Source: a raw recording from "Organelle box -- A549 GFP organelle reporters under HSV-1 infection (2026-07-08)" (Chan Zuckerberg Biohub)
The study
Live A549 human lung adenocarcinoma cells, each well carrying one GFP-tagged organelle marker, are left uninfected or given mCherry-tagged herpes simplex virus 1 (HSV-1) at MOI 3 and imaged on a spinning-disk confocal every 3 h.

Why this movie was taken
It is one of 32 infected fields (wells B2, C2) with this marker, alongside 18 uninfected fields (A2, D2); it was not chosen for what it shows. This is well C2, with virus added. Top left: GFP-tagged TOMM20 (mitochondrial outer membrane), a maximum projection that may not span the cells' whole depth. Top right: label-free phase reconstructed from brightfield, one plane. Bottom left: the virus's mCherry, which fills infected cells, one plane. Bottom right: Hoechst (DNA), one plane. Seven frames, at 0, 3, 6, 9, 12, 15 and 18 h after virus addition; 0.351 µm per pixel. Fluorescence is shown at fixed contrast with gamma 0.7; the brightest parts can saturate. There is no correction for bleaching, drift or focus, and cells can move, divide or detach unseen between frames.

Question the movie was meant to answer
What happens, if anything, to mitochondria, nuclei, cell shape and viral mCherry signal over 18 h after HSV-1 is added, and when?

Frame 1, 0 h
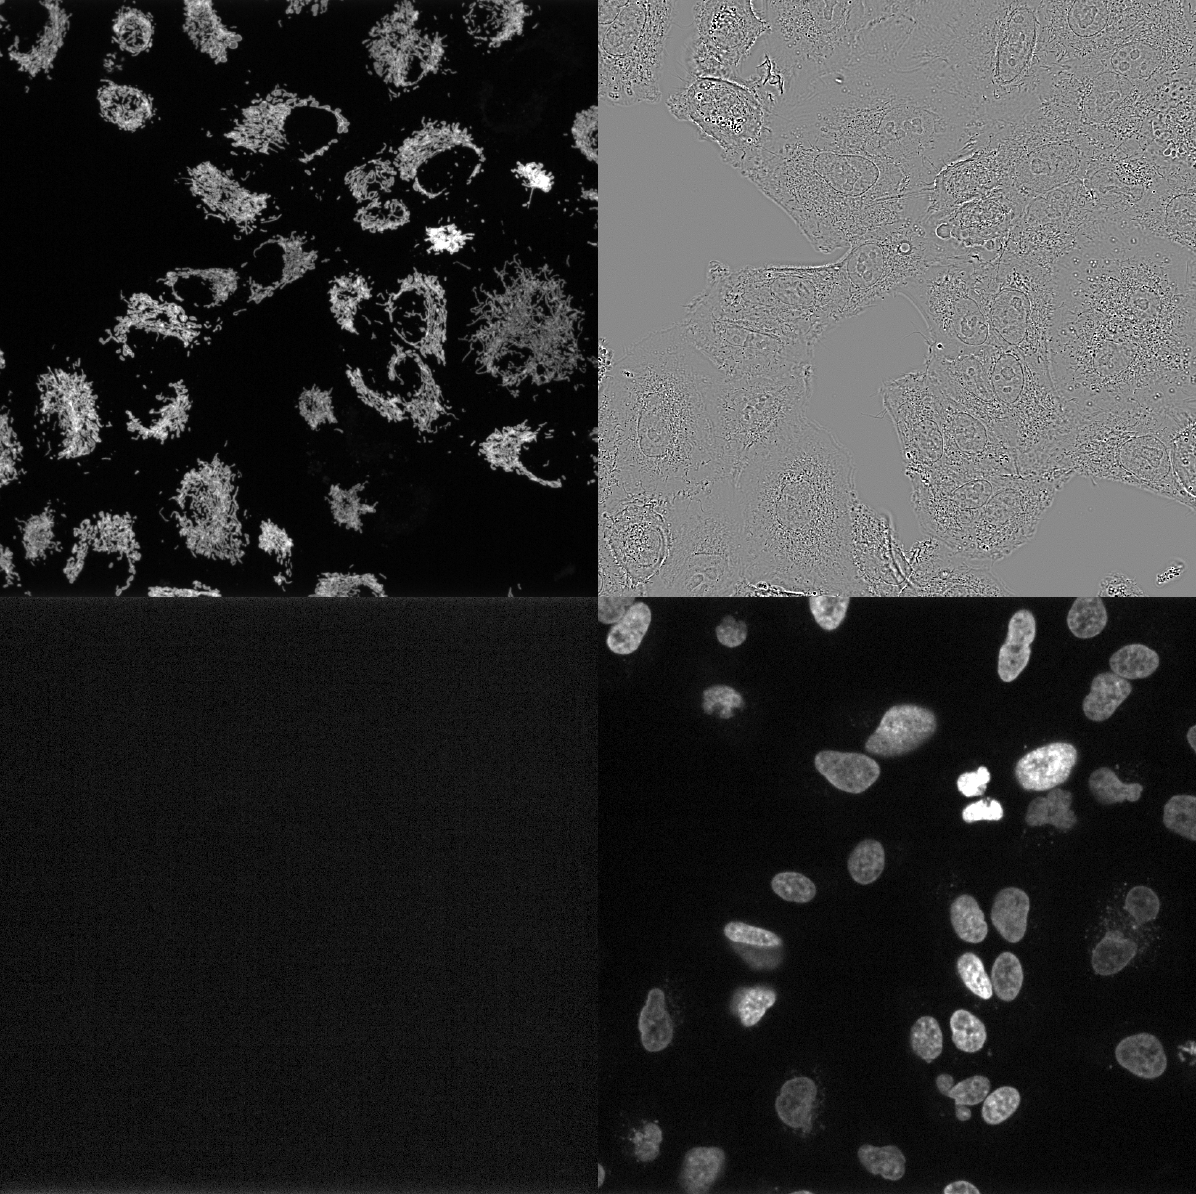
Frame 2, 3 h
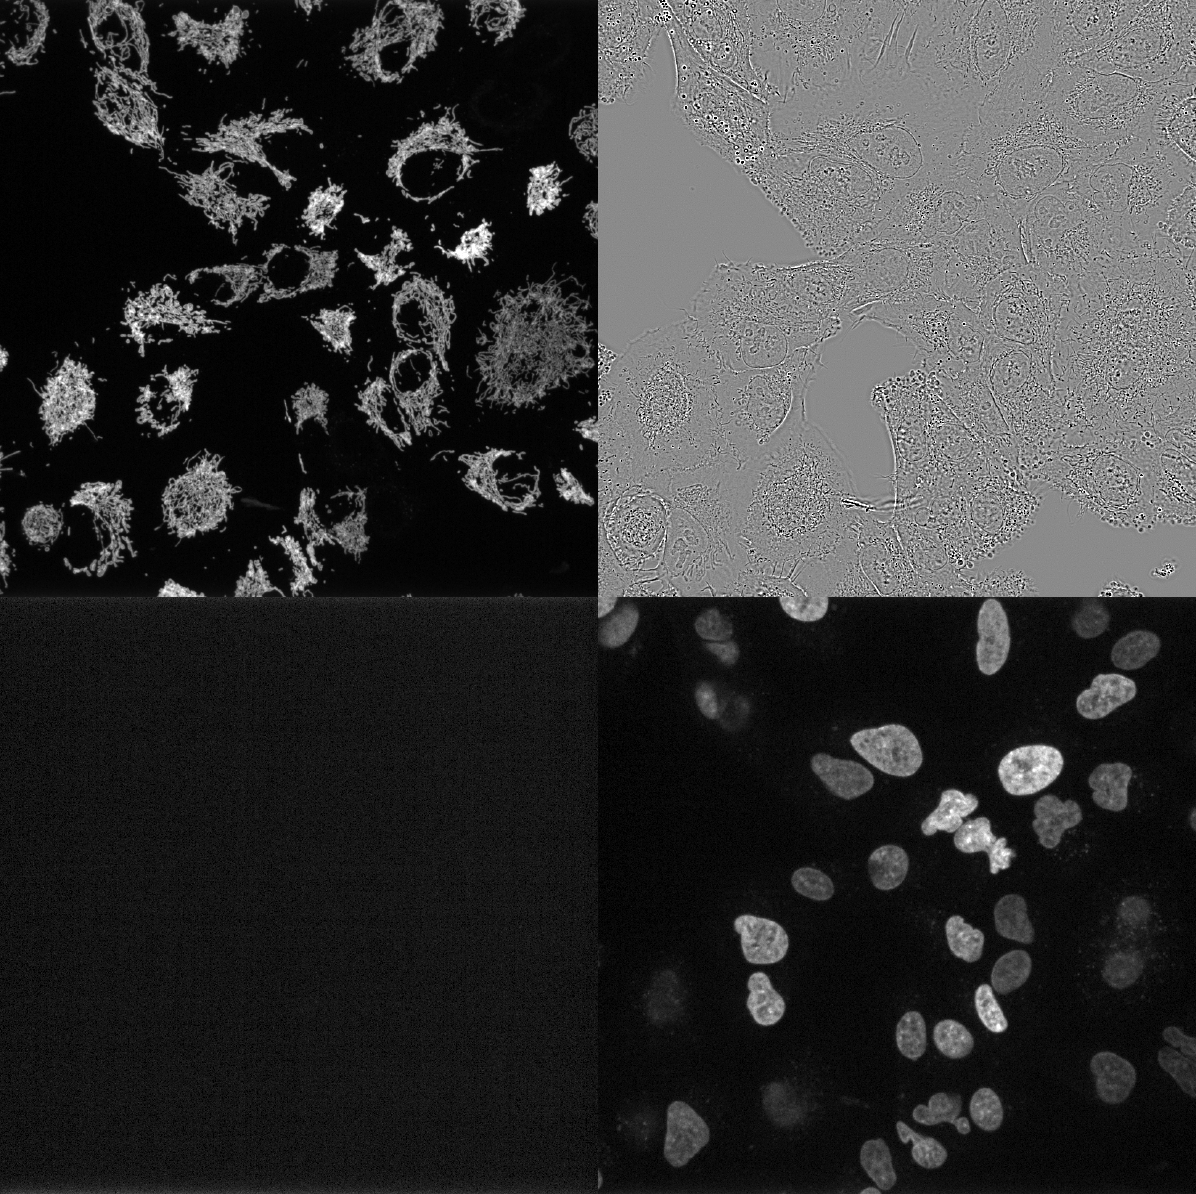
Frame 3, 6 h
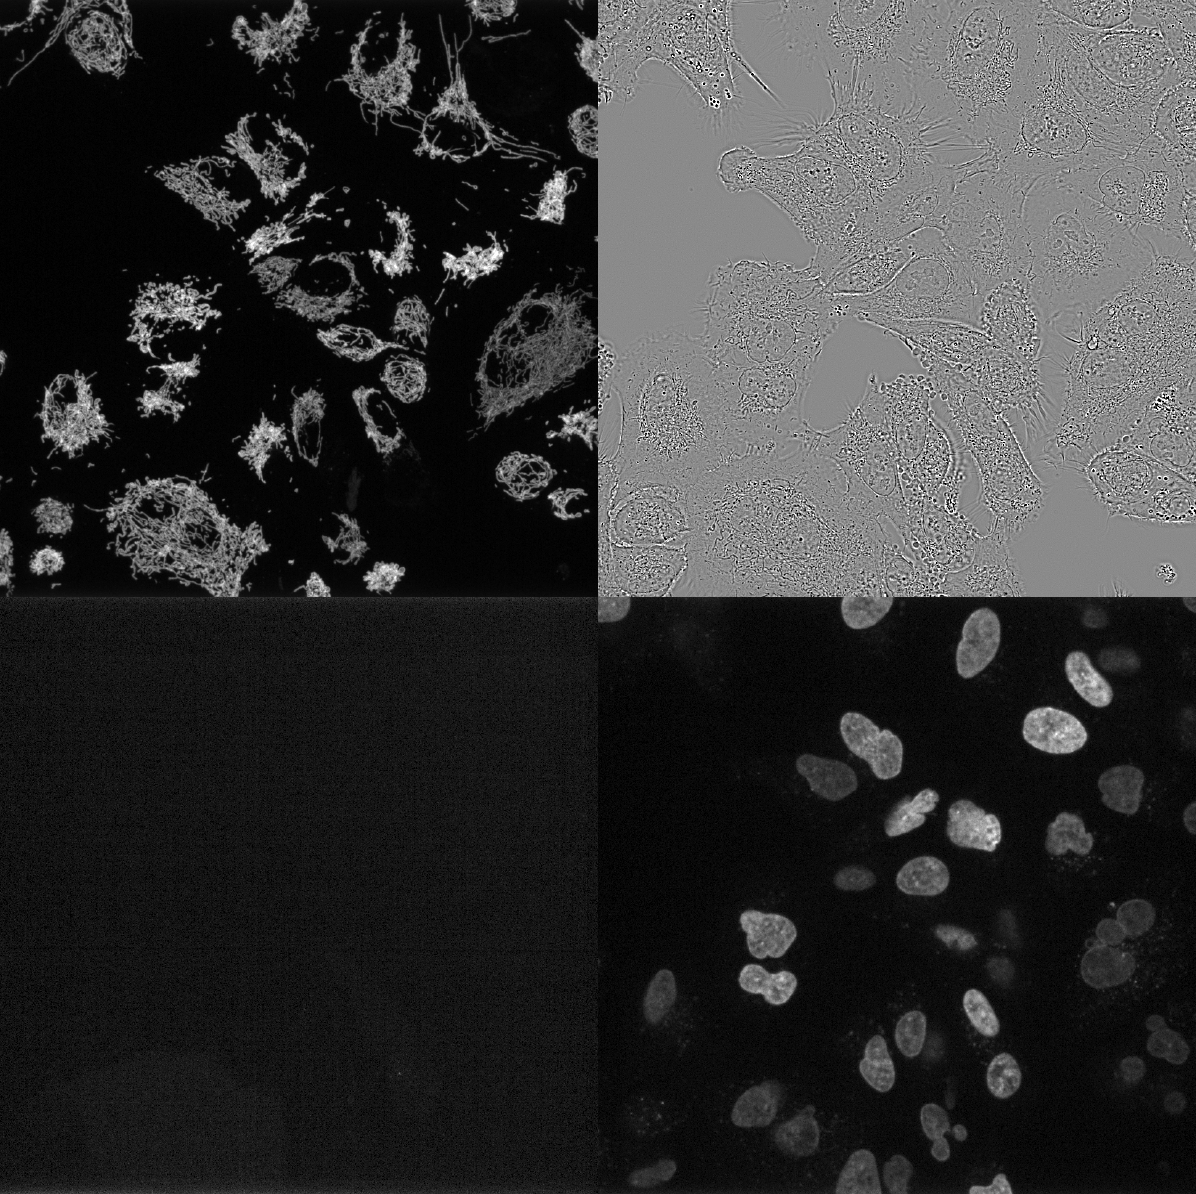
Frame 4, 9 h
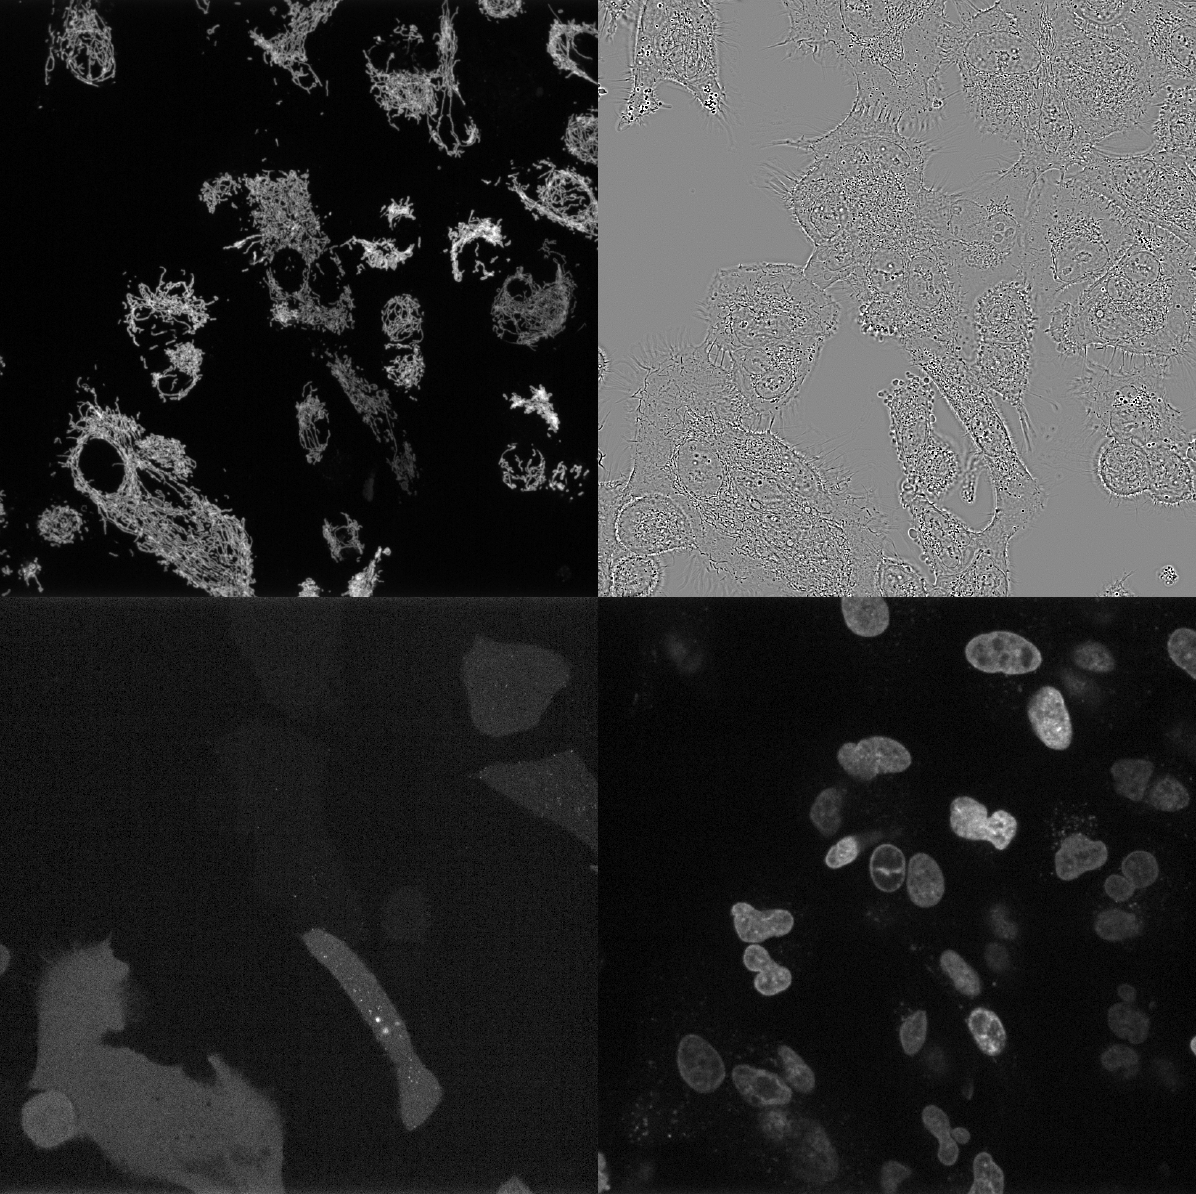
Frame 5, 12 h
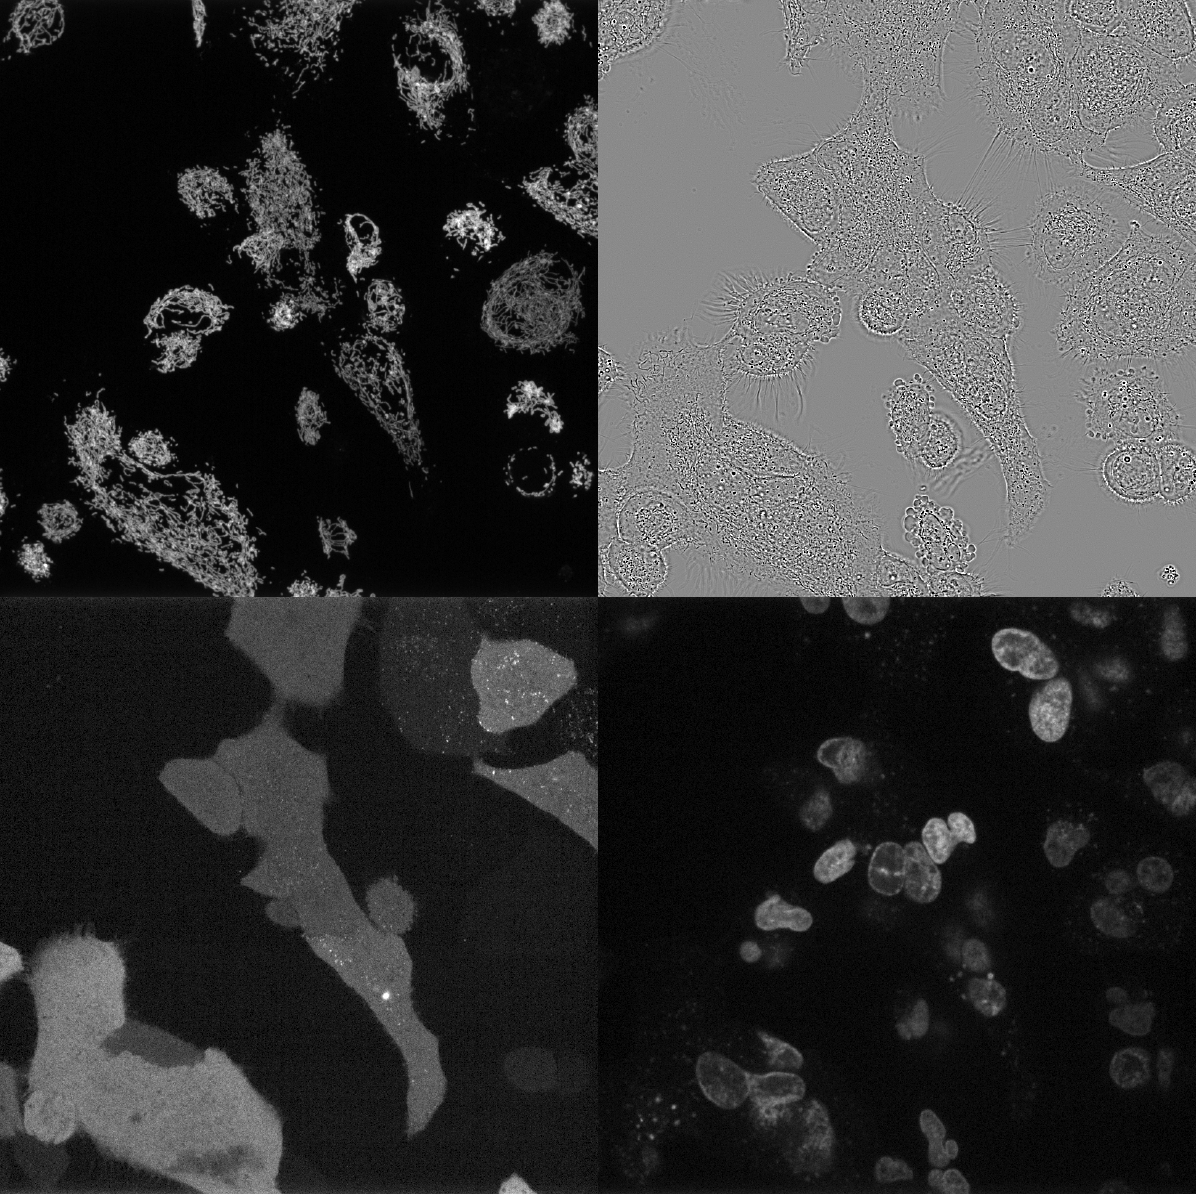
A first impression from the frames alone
Mitochondria lengthen before the viral reporter appears, then shorten as it accumulates. Seen: threads lengthen by 3 h, when no cell shows mCherry. They stay long to 9 h, then become short or granular from 12 h. Connected pieces average about 14 µm, then 17-19 µm, then 11 µm. The notes' comparisons found the same rise and fall in two other infected fields and in none of three uninfected fields. Known: HSV-1 elongates mitochondria in other cell types. Inference: an entry, tegument or stress signal may drive the early phase, and viral gene products or loss of microtubule order the later one. Changing cell spread and overlap in a projection could contribute to both.

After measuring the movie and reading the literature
Mitochondria join early, then separate, after HSV-1
In three of three filmed fields of lung cells given herpes simplex virus 1, and none of three uninfected fields, the mitochondrial network became more connected by 3 to 9 hours, beginning before the virus's red reporter could be seen, and then lost that connection from 12 hours; whether the virus itself causes the early change is untested.

First, what could not be tested: whether virus rather than inoculum handling causes the early change, and whether it is true fusion. The archive has no UV-inactivated virus, states no mock inoculum, and gives only projections every 3 h.

What is seen: in 3 of 3 infected fields from two wells, mitochondria became more connected by 3-9 h and then lost that connection; 0 of 3 uninfected fields did. In the main field mean connected TOMM20 length rose from 15.2 to 21.8 µm at 6 h and fell to 11.2 µm at 18 h. At 6 h, 63 of 103 infected patches had fewer free ends than the lower quartile of their own field at 0 h, against 38 of 157 uninfected. B2_14 is weak, 14 of 30.

Could processing make this? Thresholds and dimming do not. Overlap in the projection does not explain the early phase: in sparse zones infected free ends fall from 64.7-72.9 to 43.8-53.7 per 100 µm, while uninfected fields stay at 61.5-76.0. Without the Z-stack, movement of mitochondria in or out of the projected depth cannot be excluded. Isolated pieces did not lengthen, so I claim greater connection, not stretching.

The late phase is less specific than it looks. By eye, threads become rods and granules from 12 h. But in sparse zones the infected fields only return towards baseline and end with fewer free ends than controls. At 18 h, 59 of 97 infected patches exceeded their own starting upper quartile, but so did 82 of 206 uninfected, including 40 of 61 in A2_2. Some late change may be ageing, light or rounding.

The early phase begins before reporter: no patch passed the mCherry cut at 3 h. The link between later shortening and mCherry is only at field level. Time and mCherry explain the spread equally (R2 0.168 and 0.166, 396 patches), and within a time point the correlation is mostly weak.

The nearest paper I opened, PMC11045090, shows elongation at 4-12 h in mouse fibroblasts. PMC13585023 and PMC8609356 report late fragmentation in human cells. PMC6132932 reports shorter branches in HaCaT at 2 h, the opposite early direction. What is left as new is the reversal within one human cell culture, in three fields. Starvation or blocked protein synthesis can cause hyperfusion (PMC13336329); both inoculum medium and early host shutoff are therefore plausible, untested routes. I put the novel reading at 42%.

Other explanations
1. Inoculum or medium handling causes the early phase. For: amino-acid or glutamine lack causes hyperfusion (PMC13336329); the record does not say the uninfected wells got a mock inoculum; change occurs before reporter. Against: absent in both uninfected wells, which counts only if they were mock-treated; lasts to 9 h. About 35% for the early phase.
2. Cell spread and projection overlap. For: one maximum projection, infected patches shrink (469 to 295 µm2). Against: the early dip persists in low-overlap zones and after adjustment. For the late phase this rival is stronger, since the overshoot vanishes in low-overlap zones; rounding may account for part. Under 10% for early, about 20% for late overshoot.
3. Bleaching or threshold drift. Against: brightness-matched curves unchanged; uninfected fields dim too. Under 3%.
4. Phototoxicity or culture ageing. For: A2_2 drifts to more ends (40 of 61 patches at 18 h). Against: the other two controls drift less, and no control shows the early rise. Likely contributes to the late phase.
5. Density: uninfected fields become much fuller (A2_2 42 to 61 patches) while the infected do not, so late comparison is not density matched. Against for early: patch counts change little by 3 h while low-overlap ends already fall in infected fields only. About 10%.

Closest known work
Nearest: PMC11045090 (opened, passages): HSV-1 in mouse MEFs; elongated mitochondria at 4 and more at 8 hpi, 2.0 to 2.8-2.9 µm at 8-12 hpi. Same early direction; differs in mouse cells, fixed samples, and no later reversal in the passages read (by count it suggests early fragmentation then fusion).
PMC13585023 (preprint, opened passages): human hTERT-HEL, smaller network and shorter summed branches at 16 hpi, OMA1/OPA1 and MFN2. Same late direction; no early elongation in the passages read.
PMC8609356 (opened passages): human THP-1, fragmentation at 18 h; cites hyperfusion in a mouse model. Same late direction, no reversal shown.
PMC6132932 (opened passages): HaCaT, shorter branches and more individual objects already at 2 h, fully fragmented at 48 h. Opposite early direction.
PMC13336329 (review, opened passages): starvation and translation block cause hyperfusion; mechanism lead only.
PMC9366835 (opened passages): HCMV fragmentation by 48 hpi; no early HSV-1 hyperfusion in passages read.
Left as new: early connection followed by its loss in the same live human A549 fields, with the first phase starting before detectable reporter.

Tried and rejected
My first draft said time predicts shape better than reporter level; the regression does not support this, and I withdraw it. My first draft also stated a strong late overshoot; low-overlap zones and the 18 h control values limit it. Length of isolated unbranched pieces (75th percentile 2.4-3.1 µm): no change, so it neither shows lengthening nor the visible late shortening. Mean branch segments: change of about 0.2 µm, pixel-scale junctions. mCherry within time points: at 12 h means suggested redder cells were more fragmented in two fields (26.2 vs 21.3; 25.4 vs 19.9), medians only in B2_14 (p=0.048). Pooled bins: mCherry 50-80 gives 17.0 at 9 h (18 patches) and 25.6 at 12 h (24 patches), but mCherry 80-120 already gives 24.0 at 9 h (only 4 patches) and the 12 h value for that bin is 21.2. Automatic tracking not attempted: 3 h gaps. Microtubules and viral genes: no data.

